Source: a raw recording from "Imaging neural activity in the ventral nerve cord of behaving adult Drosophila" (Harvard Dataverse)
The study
The authors open the dorsal thorax of adult flies to image nerve cord neurons by two-photon microscopy during limb movement.

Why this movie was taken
It is one whole trial of many, collected to assess the functional properties of DNa01, a pair of descending neurons; it was not chosen for its content. A tethered adult female stands on an air-supported ball. Left: x-z cross-section of the neck connective, cutting DNa01 axons; 0.208 µm/px horizontally, vertical is depth (scale unknown; optics elongate spots). Cyan: GCaMP6s (calcium); red: tdTomato (activity-independent); white: both. Cyan rising relative to red reports calcium; shifts or changes shared by both suggest tissue motion, which is not corrected. Spots are not individually identified, may include other axons, and the fly's left/right is unrecorded. Right: simultaneous infrared side view, one snapshot per frame; steps and walking direction are not resolved. Yellow is a computed tint marking pixels that moved during that frame; black means no video (covers 0.8-245.4 s). 300 frames, 0.821 s apart, each a smoothed mean of 2 scans. Air puffs at 29.0, 33.1 and 95.3 s; behaviour otherwise spontaneous.

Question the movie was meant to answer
Does calcium in the labelled axons change during the trial, do the spots change together or separately, and how do any changes relate in time to the fly's movements?

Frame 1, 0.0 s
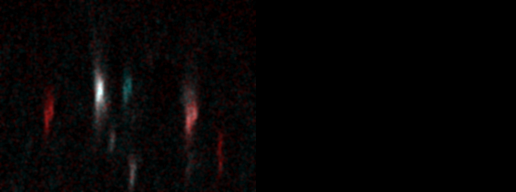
The neck connective is the cable linking the fly's brain to its ventral nerve cord, and this optical section cuts across the axons running through it. DNa01 neurons, one on each side, have cell bodies in the brain and send axons down to the circuits that move the legs. In other work right-left differences in their activity go with turning during walking [PMC12778575]. Action potentials open voltage-gated calcium channels, so GCaMP6s should brighten over tdTomato when an axon fires. Its rise and decay, plus 0.8 s sampling, blur individual spikes into slow changes. The trial asks whether the axons become active together or separately, and whether that follows spontaneous movement or air puffs.

At the start, several labelled axons already differ in marker balance. One is strong in both markers, its thin neighbour shows mainly GCaMP6s, and a large axon across the connective, about 19 µm from the first, is richer in tdTomato. The outermost profiles carry almost only tdTomato, and small, dim ones deeper carry both. The two large profiles could be the DNa01 pair, but that is a guess. Unequal expression or focus could explain these differences as well as resting calcium, so only changes over time will be informative. Without video yet, the fly's behaviour is unknown.

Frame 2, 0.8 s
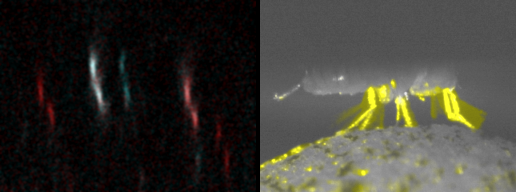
The fly is active as video begins: front, middle and hind legs all move, and the ball's surface texture moves too, so the legs are probably driving the ball rather than just grooming. Walking is the likeliest reading, but its direction and stepping cannot be resolved.

The nerve cord moves with the body. Every labelled axon shifts and stretches into a slanted or doubled profile, most plainly the outer tdTomato-only ones, each split into two similarly offset pieces. Because the whole set distorts alike in both markers, the connective probably changed position between the two scans averaged here, through leg-muscle forces or pressure changes in the opened thorax.

Calcium shows no convincing change. The strongest axon looks slightly richer in GCaMP6s, but that is within what displacement could produce, while the large axon across from it remains dominated by tdTomato. Since the fly may already have been moving at 0.0 s, that frame is not a secure resting baseline.

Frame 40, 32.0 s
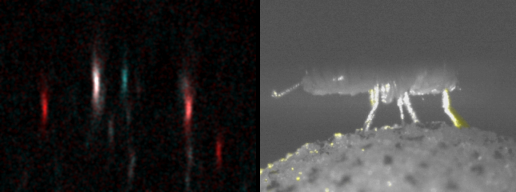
Calcium in the strongest axon drains in steps as the fly settles, then climbs again before any puff arrives. Its GCaMP6s relative to tdTomato is highest at 1.6 s, has lost about 40% by 5.7 s, and is down to roughly a third of the peak by 17-18 s. Short bouts at 7.4 and 12.3 s, in which the ball turns, interrupt this only slightly. From 19 to 28 s legs and ball are still, yet the strongest axon regains much of its GCaMP6s. That slow rise has no visible movement behind it; low-rate firing before action is one guess.

The first puff, at 29.0 s, is met by leg and ball movement at once, strongest at 29.5 s, and the strongest axon steps up to near balance by 30.4 s. The large axon across the connective, which had sunk to its lowest level, gains only a little and stays tdTomato-dominated at 32.0 s. The bout therefore engages the two unequally, and puff and movement cannot be separated.

Between 13 and 18 s the hind legs lift and sweep while the others stand, probably grooming, and the strongest axon falls to its minimum. Leg movement alone seems insufficient. The thin neighbour shows no sustained change.

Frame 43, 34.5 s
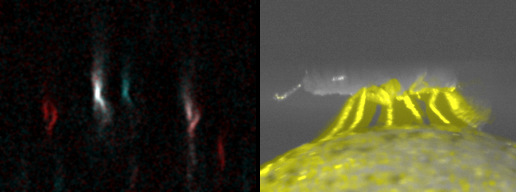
Calcium rises in both large axons as the fly breaks into vigorous movement, with the strongest axon moving first. Legs and ball are already moving at 32.8 s. The strongest axon, close to balance beforehand, reaches balance at 33.7 s, when its partner across the connective is still tdTomato-dominated. By 34.5 s the partner has nearly doubled its GCaMP6s relative to tdTomato, though it remains tdTomato-rich. Both are therefore recruited, about a frame apart; the partner starts much lower, so its delay need not mean later firing.

All the profiles bend or split, so the connective is moving again, but the outer axons stay almost purely tdTomato. Displacement alone thus poorly explains the change in marker balance, though a focus shift could contribute. The thin neighbour shows no clear gain.

Many legs now sweep widely as the ball turns, probably walking. Compared with the hind-leg bout at 13-18 s, this fits a drive linked to locomotion rather than to any leg movement. Calcium appears about a frame after movement, but GCaMP6s lag hides whether spikes came first. The second puff, at 33.1 s, falls too close to movement onset to separate a sensory response from a walking signal.

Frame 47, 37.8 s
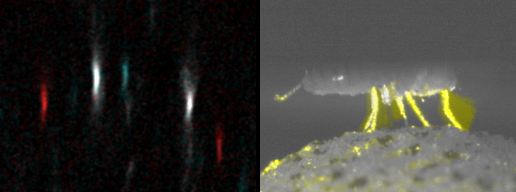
Both large axons keep gaining calcium while the fly walks, and the gain stops as the legs slow. The axon across from the strongest one climbs from clearly tdTomato-rich at 34.5 s to near balance at 35.3 s and a GCaMP6s lean by 36.9 s, almost doubling its relative GCaMP6s. The strongest axon, which started higher, rises by about a fifth and levels off by 35.3-36.1 s. The outer axons remain tdTomato-only, so the shared rise strengthens the case for calcium over displacement.

The ball is still turning at 36.9 s and nearly stops at 37.8 s, though a hind leg still sweeps. The connective steadies too, and profiles that had been doubled become single again. Both large axons slip back toward marker balance in that frame, perhaps the start of a decline, but their bright, compact cores partly saturate the display.

A rise lasting almost 4 s past the puff suggests sustained drive during walking, without excluding a prolonged puff response. The partner's later plateau could mean longer firing, or simply more room to rise from its lower starting level.

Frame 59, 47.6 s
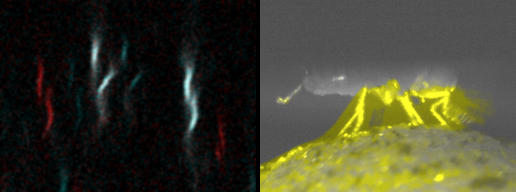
Both large axons become active again as the fly launches a second, longer movement bout, and again the axon across from the strongest one changes most. The decline suspected at 37.8 s continues briefly in that axon: it leans toward tdTomato at 38.6 s, although legs and ball are already moving strongly. It is balanced at 39.4 s, clearly GCaMP6s-rich by 41.0 s and stays so through 47.6 s, while the strongest axon gains GCaMP6s more modestly.

The outer axons stay tdTomato-only even as the whole set bends and splits at 47.6 s, so calcium explains the shift better than displacement. The thin neighbour again shows no clear gain.

This renewed rise begins about 6 s after the last puff, favouring a signal tied to walking over a prolonged puff response. Calcium again trails movement onset, as GCaMP6s lag alone could produce. The unequal gains might reflect turning, but walking direction is unresolved and the two axons differ in starting marker balance.

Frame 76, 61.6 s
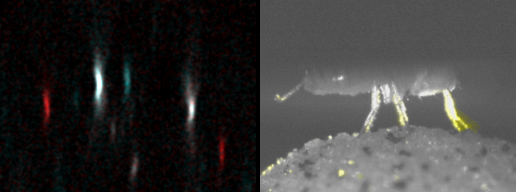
Both large axons hold their raised calcium through most of the walking bout, then part ways around the stop. From 47.6 to 59.1 s the legs sweep and the ball turns, and both axons lean toward GCaMP6s even as their profiles split and bend. With the last puff more than 20 s earlier, this plateau points to sustained drive during walking rather than lingering sensory input.

The axon across from the strongest one begins to ease from about 56 s, while the ball is still turning, and drops to balance by 61.6 s, when the ball is almost still and only a hind leg moves appreciably. Walking was still vigorous at 60.8 s, so its drive probably weakened before the fly stopped, and the end of walking deepened the fall. The strongest axon keeps a GCaMP6s lean at 61.6 s, so it may still be firing, or may clear calcium more slowly.

The outer axons stay tdTomato-only. A deeper profile comes into view in both markers, probably through tissue displacement rather than calcium.

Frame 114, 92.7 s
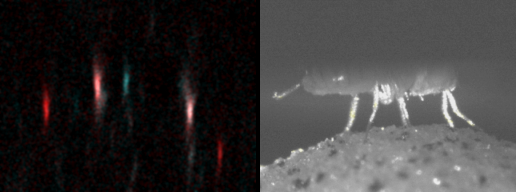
The partner's calcium now tracks short walking bouts one by one, while the strongest axon holds a plateau through them and then drains. After the stop at 61.6 s the axon across from the strongest one loses about half its relative GCaMP6s by 64.0 s. Bouts at 64.0-66.5, 71.4-73.9 and 78.8-79.6 s each lift it again, close to balance at 65.7 s and to balance at 80.5 s, and each following pause lets it fall. It leans toward tdTomato at 82.1 s despite vigorous movement, but that movement had only just resumed after a lull. Such quick swings fit slow GCaMP6s decay between separate bursts of firing.

The strongest axon stays at or above balance through these pauses and through hind-leg sweeping at 76-77 s, suggesting continued firing or slower clearance. Once the fly stands from 83.7 to 87.0 s it slides toward tdTomato; a short bout at 87.8 s slows this only briefly. By 92.7 s the fly is still and both axons are tdTomato-dominated.

The thin neighbour keeps its GCaMP6s signal, so general loss of detection is unlikely. Short bouts therefore recruit the two axons unequally, and the quiet state at 92.7 s gives the third puff a clearer baseline.

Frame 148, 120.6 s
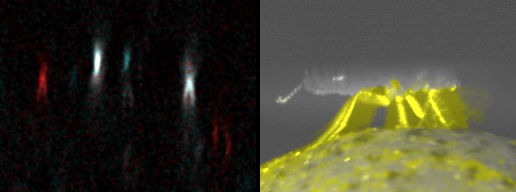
The third puff sets the fly moving at once, and the two large axons go from quiet to active one after the other. Legs and ball start moving in the puff's own frame, 95.2 s, and strongly at 96.9 s. The strongest axon begins to gain GCaMP6s by 96.9 s and by 97.7 s, though still leaning toward tdTomato, has nearly doubled its relative signal; it is balanced by 99.3 s. Its partner across the connective barely changes until 99.3 s, then rises as ball rotation picks up and is clearly GCaMP6s-rich by 102.6 s. Because puff and movement coincide, a direct sensory response in the strongest axon cannot be separated from a movement signal.

Both stay raised through 115.7 s. After movement slackens briefly at 116.6 s, the partner drops below balance by 119.0 s even though the legs are sweeping again, then returns to slightly above balance at 120.6 s. The strongest axon remains GCaMP6s-rich throughout.

The outer axons remain tdTomato-only and the thin neighbour shows no clear gain, favouring calcium over displacement. Starting from stillness, this is the clearest shared recruitment so far, probably sustained walking drive; the stagger suggests the inputs are not identical.

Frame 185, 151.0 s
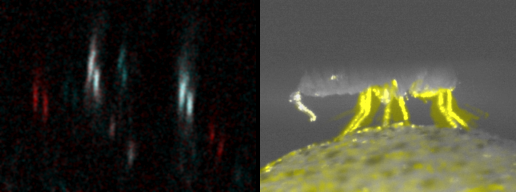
Both large axons stay active as the fly keeps moving, but the balance between them reverses. Near marker balance at 125.6 s, the axon across from the strongest one dips toward tdTomato at 128.1 s during walking, and by 130.5 s both lean toward GCaMP6s. At 136.2 s both are clearly GCaMP6s-rich while the legs sweep and the ball turns. From 142 to 145 s the strongest axon slips back to balance, whereas its partner remains GCaMP6s-rich and reaches its highest level near 148 s.

At 61.6 and 119.0 s it was the partner that faded. A fixed difference in calcium clearance or marker ratio therefore cannot by itself explain the mismatches. The two axons probably receive partly separate drive on top of a shared locomotor one, perhaps as the fly turns, though its direction is unresolved.

A free appendage at one end of the body, probably the proboscis, swings and refolds at 142-143 s as ball movement briefly weakens. The connective is displaced furthest just afterwards, at 144-145 s, which internal pressure or posture could cause. The outer axons nevertheless stay tdTomato-only, favouring calcium, although uneven focus could contribute. With the last puff nearly 56 s past, a lingering puff response is unlikely.

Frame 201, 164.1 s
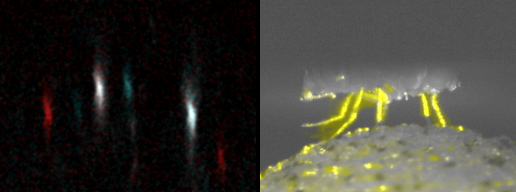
The two large axons keep separate calcium levels as sustained walking gives way to start-and-stop movement. The strongest axon drops from near balance at 151.0 s to a clear tdTomato lean by 152.7 s, across a momentary halt at 151.9 s, and stays low through 156 s although the legs sweep and the ball turns again from 153.5 s. Its partner stays GCaMP6s-leaning or balanced, dipping at 155.1 s and recovering by 156.8 s.

Renewed walking from 156 to 159 s brings the strongest axon back to slightly above balance, so both still carry strong GCaMP6s when the fly nearly stops at 160.0 s, as slow indicator decay would allow. When movement resumes at 161.7 s they diverge: the strongest axon falls toward tdTomato by 162.5 s while the partner climbs to a clear GCaMP6s lean by 163.3 s.

By 164.1 s legs move with little ball rotation, and the partner remains the more GCaMP6s-rich. Opposite changes within one bout support partly separate drive over a simple vigour signal, and one shared focus shift would not easily produce them. The outer axons stay tdTomato-only.

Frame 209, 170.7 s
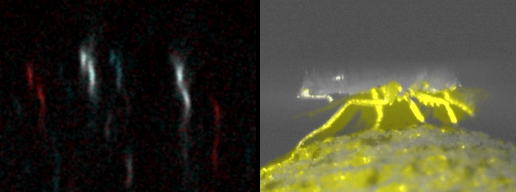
Calcium in both large axons falls during a spontaneous pause and rises again when the fly restarts, but the two axons recover at different times. The legs and ball are essentially still at 165.0 and 166.6 s. The strongest axon leans toward tdTomato by 165.0 s, and its partner across the connective drops from a GCaMP6s lean to a clear tdTomato lean by 166.6 s.

Vigorous leg sweeping and ball rotation resume by 167.4 s. The strongest axon leans toward GCaMP6s at 168.3 s while its partner is still tdTomato-rich; the partner follows by 169.9 s, and both remain slightly GCaMP6s-leaning at 170.7 s. More than 70 s after the last puff, this favours internally generated locomotor drive over a puff response.

The strongest axon also led after 32.8 s and after the third puff, so this order recurs at restarts. It supports partly separate inputs, though the partner starts this bout lower and could simply take longer to reach balance. Bending profiles leave room for focus effects, but the outer axons stay tdTomato-only and the thin neighbour shows no matching cycle.

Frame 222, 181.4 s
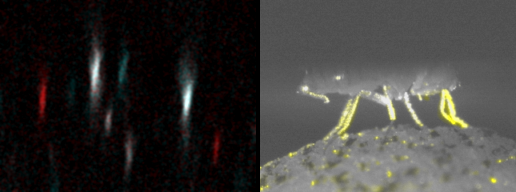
Both large axons keep their calcium raised through the renewed bout, and it has not yet collapsed as the fly slows at 181.4 s. The partner across the connective leans toward GCaMP6s from 174.0 through 178.1 s, staying near or above balance throughout. The strongest axon is less steady: it looks slightly tdTomato-rich at 174.0 s, leans toward GCaMP6s again at 175.6-178.1 s, and is near balance by 181.4 s. Its forked profile makes the brief dip as likely a displacement or focus effect as a pause in firing.

Ball rotation weakens at 172.4 s, resumes, then almost stops by 181.4 s with only small leg movements. The partner still leans toward GCaMP6s there, which slow indicator decay or continued firing could explain. Together with the absence of puffs, this fits sustained locomotor drive, while the modest imbalance adds only weak support for separate inputs. The outer axons remain tdTomato-only and the thin neighbour shows no clear gain.

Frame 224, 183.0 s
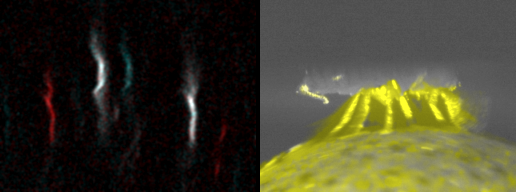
The fly restarts vigorous movement after its brief slowdown, but neither large axon shows a clear new calcium rise yet. By 182.2 s the legs sweep widely and the ball begins to turn, and both are moving strongly at 183.0 s. The partner across the connective slips from its GCaMP6s lean to about balance at 182.2 s and stays there, probably as calcium left from the earlier bout decays. The strongest axon stays near balance, perhaps leaning slightly toward GCaMP6s by 183.0 s, a difference too small to trust while its profile splits and then bends.

Unlike the restart at 167.4 s, this one begins with calcium still raised, so added firing would be harder to detect; a rise could also still be hidden by GCaMP6s lag. The outer axons bend but remain tdTomato-only, and the deeper profiles fade in both markers, as expected if leg movement is again displacing the connective.

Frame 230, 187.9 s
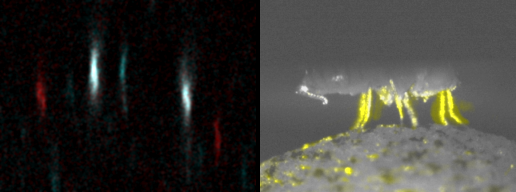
Both large axons now show the calcium rise that was missing when the fly restarted, and they rise together. The strongest axon and its partner across the connective start near marker balance, lean modestly toward GCaMP6s by 183.8-184.7 s and are clearly GCaMP6s-rich by 187.1 s. This supports the earlier suggestion that indicator lag was hiding the response, since vigorous movement had begun by 182.2 s.

Legs sweep and the ball keeps moving through 187.1 s, then both almost stop at 187.9 s, with only small leg movements left. Both axons are still GCaMP6s-rich then, much as they were near balance or above at the 37.8 s slowdown. Slow GCaMP6s decay after a shared burst of firing would explain this, though continued firing cannot be excluded.

The profiles split repeatedly, then become single as the connective steadies. Overlapping scans can make their cores brighter, but would not by themselves shift marker balance. The outer axons remain tdTomato-only, and the thin neighbour shows no sustained gain.

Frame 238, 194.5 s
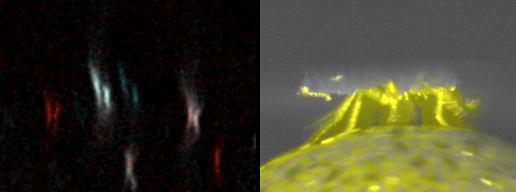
Calcium falls in both large axons while the fly stands still, but far more in the partner than in the strongest axon. Legs and ball are motionless from 188.8 through 191.2 s. Both are still GCaMP6s-leaning at 188.8 s; by 190.4 s the strongest has settled just above balance and stays there, while the partner across the connective has become tdTomato-rich and by 192.1 s has lost about half of its relative GCaMP6s. The partner's smooth decay over about 3 s fits slow indicator clearance after firing fell. The strongest axon's levelling off suggests some firing continues during the pause. Because the profiles stay compact and steady, displacement is a poor explanation.

Legs begin moving at 192.1 s, and wide sweeps with ball rotation follow by 192.9 s. The strongest axon then gains GCaMP6s, while its partner remains tdTomato-rich through 194.5 s. The same order appeared after the 167.4 s restart, again suggesting partly separate drive, although the partner starts lower and could simply take longer to reach balance. The outer axons remain tdTomato-only, and the thin neighbour shows no matching cycle.

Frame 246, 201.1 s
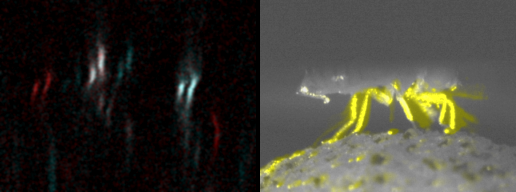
Calcium dominance passes from one large axon to the other during a single movement bout. The strongest axon leans toward GCaMP6s at 194.5-196.2 s while its partner across the connective climbs from a tdTomato lean to balance. By 197.0 s the partner is GCaMP6s-rich and keeps rising to 201.1 s, whereas the strongest slips to balance by 198.6 s and slightly below it at 201.1 s. A lower starting level could have delayed the partner's rise, but cannot explain the strongest axon falling meanwhile, so partly separate drive gains support.

Legs sweep throughout. Ball movement eases at 196-197 s, is strong again from 197.8 to 200.3 s and is slight by 201.1 s, so the handoff happens inside a walking bout rather than at a stop. In other work right-left differences in DNa01 activity accompany turning [PMC12778575]; a change in turning could underlie this handoff, but direction is unresolved.

All profiles bend or split, yet the outer axons remain tdTomato-only and the thin neighbour shows no clear gain, making displacement alone unlikely.

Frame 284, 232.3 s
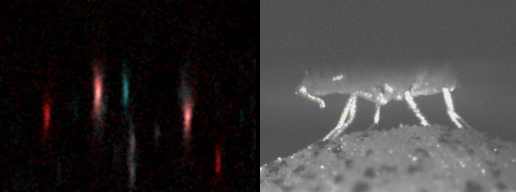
Both large axons return to a quiet state as the fly's movement gives way to its longest visible rest. While the hind legs sweep with the others planted at 202-204 s, probably grooming, calcium falls in both, to clearly tdTomato-rich levels by 206.0 s, when the fly stands still. In a short bout at 211-215 s the partner across the connective leads this time: it is about balanced at 211.7 s while the strongest axon is still tdTomato-rich, and GCaMP6s-rich by 213.4 s. The strongest starts to rise a frame or so later and never quite reaches balance. Earlier restarts had the strongest first, so the order is not fixed, again suggesting partly separate drive.

Both peak before the legs stop at 215.8 s. They then decline through the rest: the strongest approaches a low floor by about 230 s, and the partner is lower still at 232.3 s and still falling. Leg posture and ball surface look unchanged, so no bout intervenes. This decay takes many seconds, slower than the partner's fall at 188-192 s; tapering firing or slow calcium clearance could explain it. A probable proboscis movement at 216.7-218.3 s brings no new rise.

The profiles are compact and the thin neighbour keeps its GCaMP6s, so general signal loss fits poorly. Low calcium at sustained rest supports a locomotor role.

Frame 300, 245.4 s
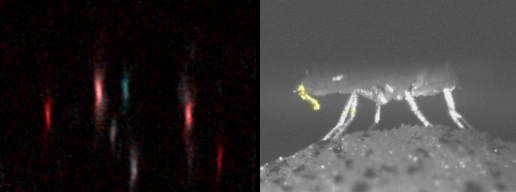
Both large axons stay quiet through the rest, even when the fly moves an appendage held clear of the ball. From 232.3 to 245.4 s the legs stay planted and the ball does not turn. The strongest axon has reached a resting floor, changing only by frame-to-frame flicker, while its partner keeps sinking slowly, losing roughly a quarter of its remaining relative GCaMP6s. The partner's long tail suggests firing or calcium is still tapering more than 20 s after the last bout.

From 242.9 to 245.4 s the free appendage at one end of the body, probably the proboscis since all the legs appear to be on the ball, moves while the legs stay still. Neither axon gains GCaMP6s across these 2.5 s, so a strong, sustained drive is unlikely, though a brief response could be missed. This agrees with the hind-leg sweeping at 13-18 s: not every movement recruits these axons.

The connective still drifts slightly, since deeper profiles appear and vanish in both markers; internal pumping or gut movement may be responsible. The video ends here, so later calcium cannot be matched to behaviour.

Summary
DNa01 neurons carry brain signals through the neck connective to leg circuits in the nerve cord. Firing admits calcium, so GCaMP6s brightens over tdTomato. Two large axons about 19 µm apart, probably the DNa01 pair but not identified, changed repeatedly. Small deeper axons carrying both markers kept the same marker balance at rest and in movement, so focus or displacement poorly explains the changes.

After draining from 1.6 to 18 s, calcium rose in both large axons with movement from 33 s, stayed high through most of the walking to 60 s, and drained to a quiet state by 92.7 s, the partner pulsing with each short bout on the way. Both rose again from 97-102 s and stayed mostly raised until about 201 s. Brief pauses at 165-167 and 188-191 s lowered it, mainly in the partner. A short bout at 211-215 s raised both before the long final rest.

On this shared rhythm the axons traded dominance, as at 142-148, 162-163 and 194-201 s. The likeliest account is shared locomotor drive plus partly separate inputs, blurred by seconds-long GCaMP6s decay.

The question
Yes, calcium changes in both large axons: relative GCaMP6s roughly doubles from stillness to ball-turning movement. They often change together (correlation 0.68 over the trial), but separate at 64-83, 119, 142-156, 162-163, 192-201 and 211-212 s. Rises lag movement by about one to two frames, and falls follow stopping over several seconds. Ball movement smoothed with a 3-4 s decay follows most of either trace, so walking state explains much, though not the differences between axons. Hind-leg sweeping alone (13-18, 202-204 s) and probable proboscis movement at rest accompanied no rise. One rise, in the strongest axon at 19-28 s, came with no visible movement.

All three puffs coincided with movement in the same frame, so a direct puff response cannot be separated here. In another trial of this fly the partner rose within about 1 s of a puff while the legs were still, hinting at one. Firing order, turning and axon identity remain unresolved.

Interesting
1. The large axons exchange dominance within continuous movement (194-201 s), and move in opposite directions at 162-163 s. In other work right-left differences in DNa01 follow rotational velocity [PMC12778575]. I am confident in the exchange, not its meaning. Faster imaging with ball-rotation tracking, then silencing one DNa01, would test it.

2. The connective shifts along depth with behaviour: one way during hind-leg sweeping (2-3, 14-15, 76 and 202-204 s), furthest just after a probable proboscis movement (144-145 s), and slowly back during long rest. Abdominal pressure or posture could move it. I am fairly sure of the shifts, unsure of the cause. tdTomato registration against leg angles and abdominal movement would test it.

3. The thin neighbour keeps its GCaMP6s through activity and rest. It may be another cell type, tonically active or simply strong in GCaMP6s and weak in tdTomato. I am confident it does not rise with walking, but not why. Tracing it to its cell body and recording its voltage would distinguish these.

